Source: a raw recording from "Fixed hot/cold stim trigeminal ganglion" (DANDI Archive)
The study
Two-photon calcium imaging in larval zebrafish while flowing water is warmed and cooled in a fixed sequence, asking how neurons of the trigeminal ganglion (somatosensory neurons of the head) respond to hot and cold. The study description also names the lateral hypothalamus.

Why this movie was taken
One of many recordings, several planes per fish, each with its own run; not chosen for what it shows. Fish 45, 6 days post fertilisation, nac -/-; Elavl3-H2B:GCaMP6s, a nuclear indicator in neurons that brightens as calcium rises. The file name says 'vglut', possibly an unlisted second label. Single grey panel, one plane (index 1) aimed at the ganglion; neighbouring brain and ganglia may be included, and nothing is labelled. 0-1073 s, 198 frames, 5.4 s averaged each, so brief events are blurred; 0.434 µm per pixel, fixed contrast, no motion or bleaching correction. Sideways or depth shifts can mimic activity. Water: about 24 °C at 30 s, 19 at 79 s, 25 at 107 s, 31 at 173 s, 29 at 197 s, 33.5 at 227 s, 32 until 320 s, 18 at 416-500 s, 25 at 545-628 s, 32 at 661-734 s, 24 at 870 s, 18 at 924-972 s, 29 at 1020 s, 25 at 1053 s, 31 at the end.

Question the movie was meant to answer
Do nuclei in this plane change brightness with water temperature, which ones and when, and can this be told apart from tissue movement?

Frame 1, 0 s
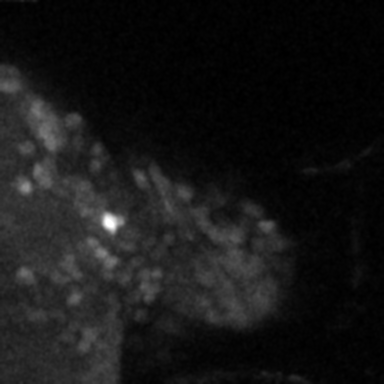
Trigeminal sensory neurons link the skin of the head to the hindbrain. Each sends one process to the skin, where free endings sense temperature, touch and irritants, and another into the hindbrain. In other larval zebrafish work, trigeminal neurons carrying the heat channel Trpv1 are activated from about 28 °C upward (PMC4294643), whereas Trpa1b mainly detects irritants, and neurons lacking it still answer noxious heat (PMC12633415). Separate trigeminal neurons increase or decrease firing with heating; how cold is sensed is less clear. Firing lets calcium in, some reaches the nucleus, and H2B:GCaMP6s brightens, slowly enough that a response should outlast the spikes. Warming and cooling the water twice will test whether the same nuclei follow temperature repeatedly.

At the start, probably near 24 °C, most neurons sit at a dim baseline, visible as round nuclei, single or in small clusters, in a diffuse background. Those between the broad tissue mass and the rounded lobe may be ganglion neurons, but no landmark confirms this, and either flanking tissue could include brain. One nucleus, with a dimmer neighbour touching it, far outshines the rest. It could be active, hold high resting calcium, express more indicator or carry the possible vglut label; one frame cannot say. A true response should change one nucleus while its neighbours stay steady; movement should shift or dim them together.

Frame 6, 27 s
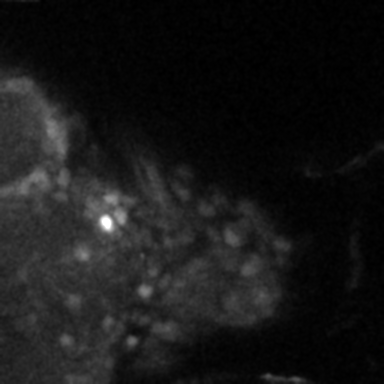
The tissue is moving through the imaging plane, so this interval says little about neuronal firing. Across the whole region, one set of nuclei is replaced by another: the short chain beside the brightest nucleus fades by about 16 s, other nuclei emerge nearby and in the lobe, and a curved wall of labelled tissue opens around a dimmer interior. Calcium cannot create such new anatomy. The change is fastest before about 16 s and then slows, probably as the fish or its mounting gel settles by several micrometres, about a nucleus's thickness; a slow body movement is possible too.

The brightest nucleus stays in place and becomes a clean oval, while its touching neighbour separates and brightens and another appears beside them, most simply because they are coming into focus. Its persistence fits high indicator or calcium levels, but does not decide between them. I earlier expected movement to shift or dim neighbours together; a depth shift can instead brighten some and dim others, so responses must be judged from a later, stable baseline.

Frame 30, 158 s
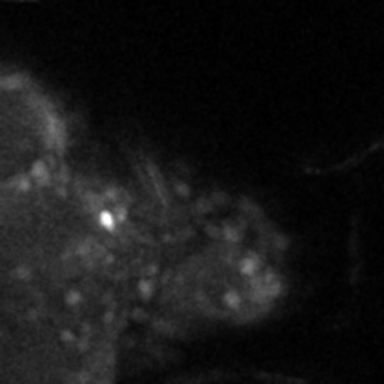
A group of ganglion-region neurons probably fires as the water cools. From about 60 s, near 21 °C, several nuclei in the outer cluster brighten; two adjoining nuclei beside the brightest one then shine out of near-background and peak at 76 s, and one on the lobe side of the fibre-like strip peaks at 82 s. The curved wall, the lobe and the nearby single nucleus change little over this time, and the tissue drifts by only about 1 µm, so a calcium rise explains this better than a depth shift. The pair has nearly faded by 93 s, but the water is rewarming from 79 s, so this step cannot separate neurons that answer cooling from neurons that answer cold. It also cannot exclude touch from the flow or spontaneous firing.

As the water warms past about 29 °C, the distal lobe nuclei brighten by 158 s, well above their level one frame earlier. The tissue jumps in depth between 147 and 153 s, but the anatomy is steady from 153 to 158 s, so this late rise is probably calcium. The anatomy at 114 s closely matches 27 s, so the tissue shifts back and forth rather than settling one way.

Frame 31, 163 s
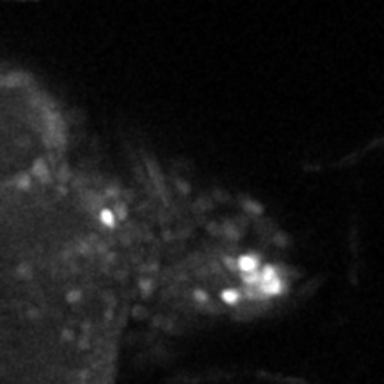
Neurons at the tip of the lobe fire together as the water warms, at about 30 °C: this is the clearest calcium response so far. After a faint start at 158 s, two nuclei already visible there and a tight group beside them become as bright as the brightest nucleus within one 5.4 s frame, and a more proximal lobe nucleus and one in the outer cluster emerge. The tissue slides by about 1 µm, but the curved wall, the brightest nucleus and the nuclei beside the lobe barely change or dim a little, so movement cannot explain so large and local a rise.

So sudden a rise during gradual warming suggests a threshold, perhaps heat-gated channels such as Trpv1 opening; in other work, zebrafish trigeminal neurons with Trpv1 are activated from about 28 °C (PMC4294643). However, the tissue jolted in depth at 147-153 s, just before the response began. The fish may have moved, so touch or self-motion could also have driven these neurons. The second warming should help decide.

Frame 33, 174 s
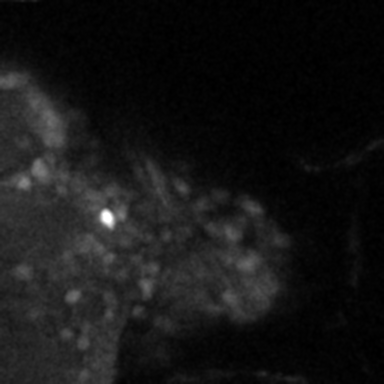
The lobe-tip neurons have stopped firing, or nearly so, although the water is still warming to about 31 °C. By 169 s their nuclei have together fallen to about a third of their peak signal above the surroundings, and by 174 s to about a twentieth, while the curved wall and brightest nucleus barely change. The rest of the field keeps its form through both steps, so falling calcium explains the loss, with little need for a change of focus. The signal halves about every 2-3 s, which is plausible for nuclear GCaMP6s reporting calcium clearance after a short shared burst.

The brief response weakens my suggestion of a simple heat threshold, since channels held open by warmth should keep these neurons active. Rapid adaptation could still explain it, but so could touch or a body movement that stimulated these cells shortly before 163 s.

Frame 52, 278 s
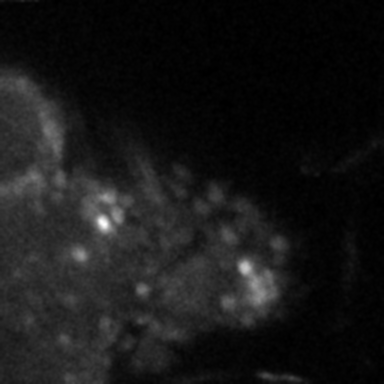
The lobe-tip neurons fire in repeated shared bursts through the warm period. They are quiet as the water dips to about 29 °C, then light up at 212-218 s as it rises to 32 °C, fall quiet at 223-229 s close to the 33.5 °C peak, fire again at 234-240 s, and then stay dim until a fourth burst at 278 s, with the water holding near 32 °C. Each time a round nucleus and the tight group beside it rise several-fold within one frame and are back near baseline one or two frames later. The curved wall, the brightest nucleus and its neighbours barely change from 261 to 278 s, and the earlier bursts also come without a matching change around them, so calcium explains them better than movement does.

Warmth therefore seems to permit intermittent bursts rather than set a steady rate: these neurons fire and fall silent both near the peak and at constant temperature. They probably share a drive, such as struggling, touch or spontaneous bursting, which warmth makes more likely.

Around the brightest nucleus, several neighbours and a nearby single nucleus sharpen between 229 and 245 s as the wall changes shape, so this is probably depth drift rather than firing. The sideways drift follows the rate of warming or cooling with a delay of about 15 s, so the temperature changes probably move the tissue themselves.

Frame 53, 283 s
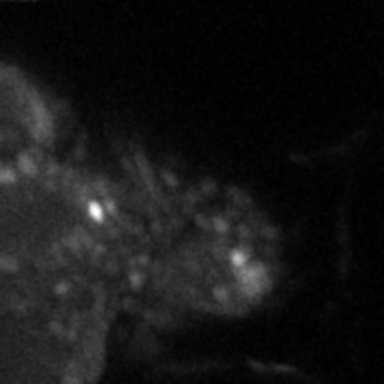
The fish, or the tissue around the ganglion, has probably just moved, while the lobe-tip neurons still hold raised calcium. Every structure shifts the same way by about 6 µm, roughly a nucleus's width, and the depth changes too: the curved wall changes shape, the nuclei around the brightest one fade or vanish, the nearby single nucleus is lost, and others emerge below the wall. Those losses are not evidence that neurons fell silent.

The lobe-tip nuclei remain well above their surroundings, although the tight group is dimmer and more blurred. Slow calcium clearance, continued firing or loss of focus could explain this.

This burst appears one frame before the displacement, so the neurons may have fired before a struggle or shared its trigger. However, none of the three earlier bursts, at 163, 212 and 234 s, was followed by such a movement, and the jolt at 147-153 s came before a burst rather than after it. The burst therefore does not need a large movement and does not reliably lead to one. With 5.4 s averages, a brief earlier movement could also be hidden.

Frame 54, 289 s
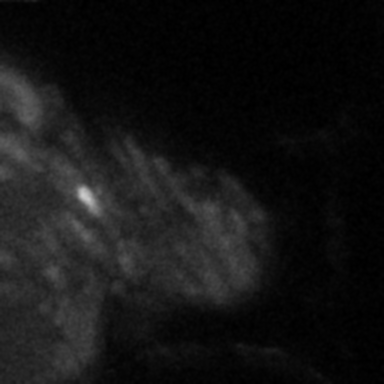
The fish is probably struggling or shifting its head now, so this frame says almost nothing about which neurons are firing. The whole region, including the lobe's edge, moves the same way by about another 8 µm. Nuclei in separate places are also drawn out along one shared diagonal: the brightest becomes a longer, dimmer streak, and its neighbours and the lobe interior smear likewise. That fits tissue moving within the 5.4 s average, which is faster than the slow drift seen while the water warms and cools. In other larval zebrafish work, larvae swim faster as water heats, clearly so at 34.5 °C and above (PMC4294643), so water near 32 °C may contribute, but one episode cannot show that.

The lobe-tip neurons can no longer be picked out. Their signal also collapsed within one frame after the 218 s burst, in still tissue, so calcium clearance could account for much of this loss; smear and loss of focus must add to it here.

This is the only burst so far followed by a large displacement, so a shared trigger for firing and struggling is possible but not the rule.

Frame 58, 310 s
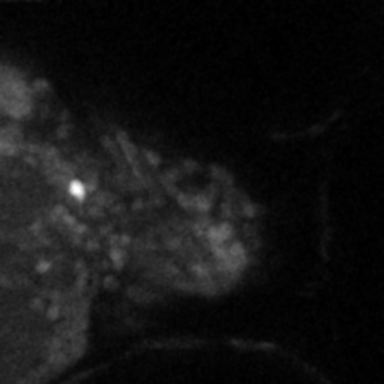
Neurons at the lobe tip fire together for a fifth time, with the water still near 32 °C. The tissue stops moving fast by 294 s: the brightest nucleus is a compact oval again, confirming that its streak came from movement. Through 305 s the lobe stays dim, then by 310 s a distal band of several nuclei and a separate nucleus nearer its lower edge brighten within one frame. The brightest nucleus, the nuclei ringing the lobe's dark gap and the cluster at its base barely change, so a calcium rise explains this better than movement. The burst is weaker than the others and the depth differs, so these may be neighbours or a grazing section of the same cells.

No large movement is visible in the frames just before this burst, which further weakens self-motion as the trigger. All five bursts, at 163, 212, 234, 278 and 310 s, came at about 29-33 °C, some 20-50 s apart with quiet periods between, so warmth makes intermittent firing more likely. Touch from the flow or spontaneous bursting in warm tissue remains possible.

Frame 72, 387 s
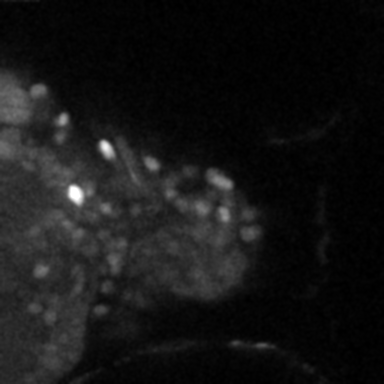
Separate neurons become active one after another as the water cools from 32 °C toward 18 °C, making this the strongest evidence yet for cooling responses. The lobe-tip band active at 310 s has faded by 321 s and stays dim. A nucleus at the lobe's outer side then brightens by 338-349 s, as does one near the brightest nucleus. An elongated nucleus beside the fibre-like strip rises faintly by 359 s and strongly by 376 s, followed by a pair beyond the dark gap.

The strip, gap and brightest nucleus keep their form despite a small drift, so calcium explains the large rises best; depth drift may add to weaker ones. The staggered onsets could reflect different cold thresholds. The nucleus near the brightest one fades by 387 s, and one at the gap's near edge flares only around 376 s, while the elongated one stays bright, so some cells may signal the change and others the cold itself.

The outer cluster also brightens, as it did during the first cooling, which strengthens the case for cold. The next cooling can test these cells.

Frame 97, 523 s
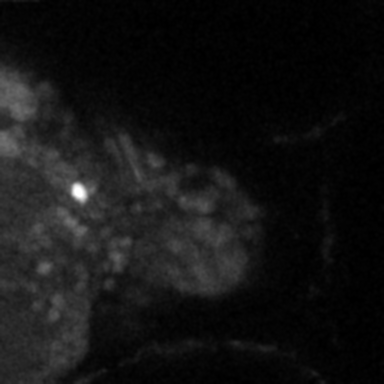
The cold-associated neurons take turns firing, then most fall quiet before rewarming is under way. As the elongated nucleus beside the fibre-like strip dims at 392-398 s, the one across the strip rises and peaks at 403-409 s, while others brighten around the outer lobe, near the brightest nucleus and toward the upper tissue mass up to about 425 s. With the water holding at 18 °C, the neuron at the gap's near edge then fires strongly for about 25 s, from 447 to 468 s, overlapping with a second burst of the elongated one that peaks at 452 s. A nucleus at the lobe's outer side also bursts twice, at 414 and 468 s, while one at the outermost edge peaks near 420 s and decays slowly. By 479 s most have dimmed, and by 501 s nearly all have, which suggests adaptation to sustained cold.

The strip, the gap and the brightest nucleus keep their form and drift by less than 1 µm throughout, and neighbouring cells rise while others fall, so these changes reflect calcium rather than focus, including the elongated cell's silence between its bursts.

Repeat bursts at steady 18 °C weaken my idea that staggered onsets reflect fixed cold thresholds; cold may instead raise the chance of irregular bursting, though spontaneous firing remains possible.

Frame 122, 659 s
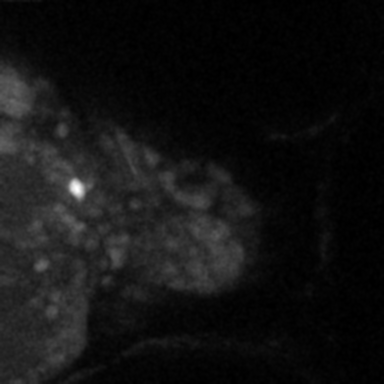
The lobe-tip neurons burst again as the water rewarms: at 654 s, near 30 °C, a crescent of several nuclei lights up within one frame, and by 659 s it is back near its resting level although the water is still warming. They had been silent since 310 s, through the whole cooling, cold and 25 °C periods, so their return strengthens the link to warmth. The brightest nucleus and the gap wall change little around the burst, so calcium explains it.

Most other neurons stay quiet through the hold near 25 °C, and the cells active during cooling do not light up again as a group, which supports a link to cold. One neuron between the brightest nucleus and the upper tissue mass does fire: its nucleus begins to rise at about 605 s, stays bright to 637 s and has faded considerably by 654 s. Its surroundings barely change, so calcium explains it best. It starts before the recorded warming and fades as the water nears 32 °C, so heating probably did not trigger it; spontaneous firing is plausible.

Two other nuclei flare singly, one on the outer lobe edge at 545 s and, weakly, one at the lobe's inner side at 615 s, showing that some cells fire without a clear temperature change.

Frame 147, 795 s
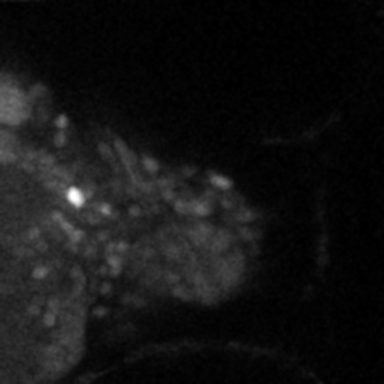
The lobe-tip neurons burst repeatedly through the second warm period, firmly tying intermittent firing to warmth. After the 654 s burst the same crescent fires at 664-670 s as the water reaches 32 °C, at 708 s, the strongest of these, at 730-735 s, and at 768-773 s when cooling has brought the water to about 30 °C. Between bursts it is near baseline, and it is quiet by 779-795 s as the water falls below 29 °C. The brightest nucleus and nearby gap wall change much less, so drift cannot explain the transients. Bursts again come every 15-40 s at steady temperature, so warmth gates the firing without timing each burst.

A neuron beyond the dark gap does not fire with the lobe. It peaks at 719-724 s, at steady 32 °C, and at 784-790 s during cooling, each time 10-20 s after a lobe burst, while the lobe is silent. If it belongs to the pair active around 387 s, my cold assignment for that pair was too specific. It is already fading at 795 s, when a nucleus near the brightest one lights up at about 27 °C. A similarly placed nucleus did so at 349-359 s, at about the same temperature in the previous cooling, supporting a repeatable cooling response, although its identity is uncertain.

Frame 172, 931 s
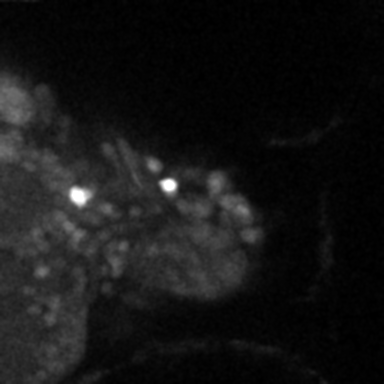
Cooling again recruits ganglion-region neurons, the strongest evidence so far for a repeatable cold response. From 817 to 861 s, as the water falls toward 24 °C, the neurons lit at 795 s fade and the lobe stays dim. Then the neuron at the gap's near edge lights up by 888 s, near 22 °C, and fires in two bursts, at 893-899 s and 920-937 s. The one on the lobe side of the fibre-like strip peaks between them, at 904-910 s, and has dimmed by 931 s, when the gap-edge neuron rivals the brightest nucleus. Cells beyond the gap and around the outer lobe rise more gradually. The strip and gap barely change form from 888 s, so drift cannot explain this.

Matching positions lit during the previous cooling, so these are probably the same cells. Activity mainly below about 24 °C suggests that cold itself matters more than the onset of cooling, reviving a loose threshold. The gap-edge cell's double burst during steady cooling, with its neighbour firing in the pause, points again to irregular bursting in turn. The nucleus touching the brightest one also gains signal, but depth drift may contribute.

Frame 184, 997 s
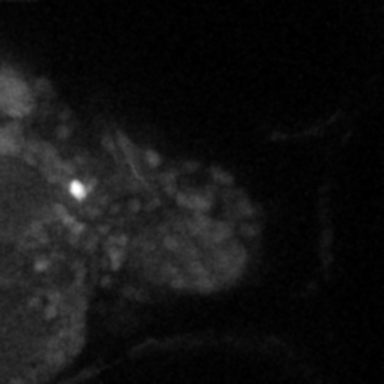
The cold-responsive neurons split into brief and longer responders while the water holds at 18 °C. The gap-edge neuron's nucleus dims at 942 s and has lost most of its signal by 953 s. The strip and gap keep their form, so calcium is clearing after a burst, and steady cold does not keep this cell firing. As it fades, a nucleus at the outer lobe edge peaks around 948-964 s and one below the brightest nucleus flares at 937-948 s. Such staggered turns again suggest adaptation and irregular bursting rather than a sustained signal shared by all.

The nuclei beyond the gap, raised since about 931 s, decline gradually from about 953 s and are close to baseline by 986-997 s. Their decline starts about 20 s before rewarming at 972 s, so adaptation must contribute, and the loss of cold may finish it. The tissue shifts by about 2 µm by 997 s, the usual drift when the water warms, so some of the final dimming, including that of the strip-side nucleus, is probably focus. The lobe-tip neurons show no burst in the cold.

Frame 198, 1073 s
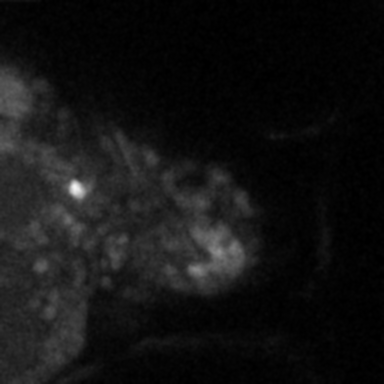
Neurons at the lobe tip burst twice, each time as the water warms quickly. They light up together at 1008-1013 s, near 28 °C, are quiet by 1019 s although the water is near 29 °C and stay quiet as it dips toward 25 °C, and fire again at 1073 s as it reaches about 31 °C. The same crescent of nuclei returns while the gap and brightest nucleus keep their form, so these are probably the same cells and calcium explains the rise, despite slight drift.

The first burst, at about 28 °C, is the coolest seen. All twelve bursts in the recording fall at about 28 °C or warmer, which fits the temperature from which Trpv1-bearing trigeminal neurons are activated in other work (PMC4294643), although this movie does not identify the channel. Silence at nearly 29 °C after 1013 s, and bursts during steady warmth, still mean that warmth allows firing without fixing when it occurs; touch remains possible.

A nucleus at the lobe's outer edge flares at 1035 s, during the dip toward 25 °C; others there and beyond the gap brighten at 1062-1068 s, when the water is already rewarming. That could be separate cooling-linked cells firing late, but irregular firing explains it at least as well.

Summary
Trigeminal sensory neurons carry temperature, touch and irritant signals from the skin of the head to the hindbrain. Calcium entering during firing brightens their H2B:GCaMP6s nuclei. Here, two spatially separate groups respond to opposite temperatures, in intermittent bursts rather than steadily.

Lobe-tip neurons fire together twelve times: 158-169, 212-218, 234-240, 278-283, 310, 654, 664-670, 708, 730-735, 768-773, 1008-1013 and 1073 s. Every burst falls at about 28 °C or above, which is about a third of the recording; none comes during cold or at 25 °C. They are quiet between bursts, even in warm water. Neurons around the dark gap, fibre-like strip and outer lobe fire one after another during cooling and cold (about 60-93, 338-479 and 888-975 s), many fading before rewarming. Isolated flares at 545-637 s show firing without clear temperature change.

The tissue drifts in step with the rate of warming or cooling, about 15 s behind it, jumps in depth at 147-153 s, and the fish probably struggles at 283-289 s. The brightest nucleus persists throughout, which suggests high expression, resting calcium or another label, but it is also at least a quarter brighter at 18 °C than at 32 °C with the tissue in nearly the same place.

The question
Yes for two groups, with limits. The lobe tip rises several-fold within a frame in nearly every burst while neighbouring structures keep their form, including bursts at steady 32 °C when drift is small. The gap-edge neuron fires at 365-376, 447-468, 888-904 and 915-942 s, all in cooling or cold. A separate run of another plane in this fish shows the same split: lobe bursts only in warm water, at partly different times, and outer cells active in all three coolings. Temperature therefore sets when firing is likely, not each burst. Movement dominates at 0-27 and 283-289 s, and slow drift tied to heating can mimic weak responses. Few cycles, 5.4 s averaging and no touch or flow control prevent firm tuning claims, and without landmarks I cannot confirm which cells are trigeminal.

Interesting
1. Lobe-tip neurons burst together, 15-50 s apart while the water is warm. They may carry Trpv1, which activates trigeminal neurons from about 28 °C in other work (PMC4294643), with adaptation making firing intermittent; or warmth may favour struggling that drives them. Only the 278 s burst is followed by a large displacement, so movement is not required. Synchrony and the link to warmth are fairly certain; the cause is not. Test by imaging faster, filming the tail, removing Trpv1, and presenting flow and temperature separately.

2. Cold-associated neurons take turns: the strip-side neuron peaks at 910 s between two gap-edge bursts, and the elongated and gap-edge neurons fire again at steady 18 °C. Cold may raise the chance of bursting, with adaptation, rather than set a sustained rate. I am confident of the intermittency and fairly confident of the cold link. Test with many repeated steps and holds, constant-temperature controls, and volumetric imaging.

3. The brightest nucleus dims in every warm hold and recovers in cold. It could be a tonic cold-sensing neuron, or the indicator itself may glow less when warm, since a nearby quiet nucleus also falls, but less. This is tentative, because the nucleus often reaches the display ceiling. Test with a calcium-insensitive nuclear label in the same cells.

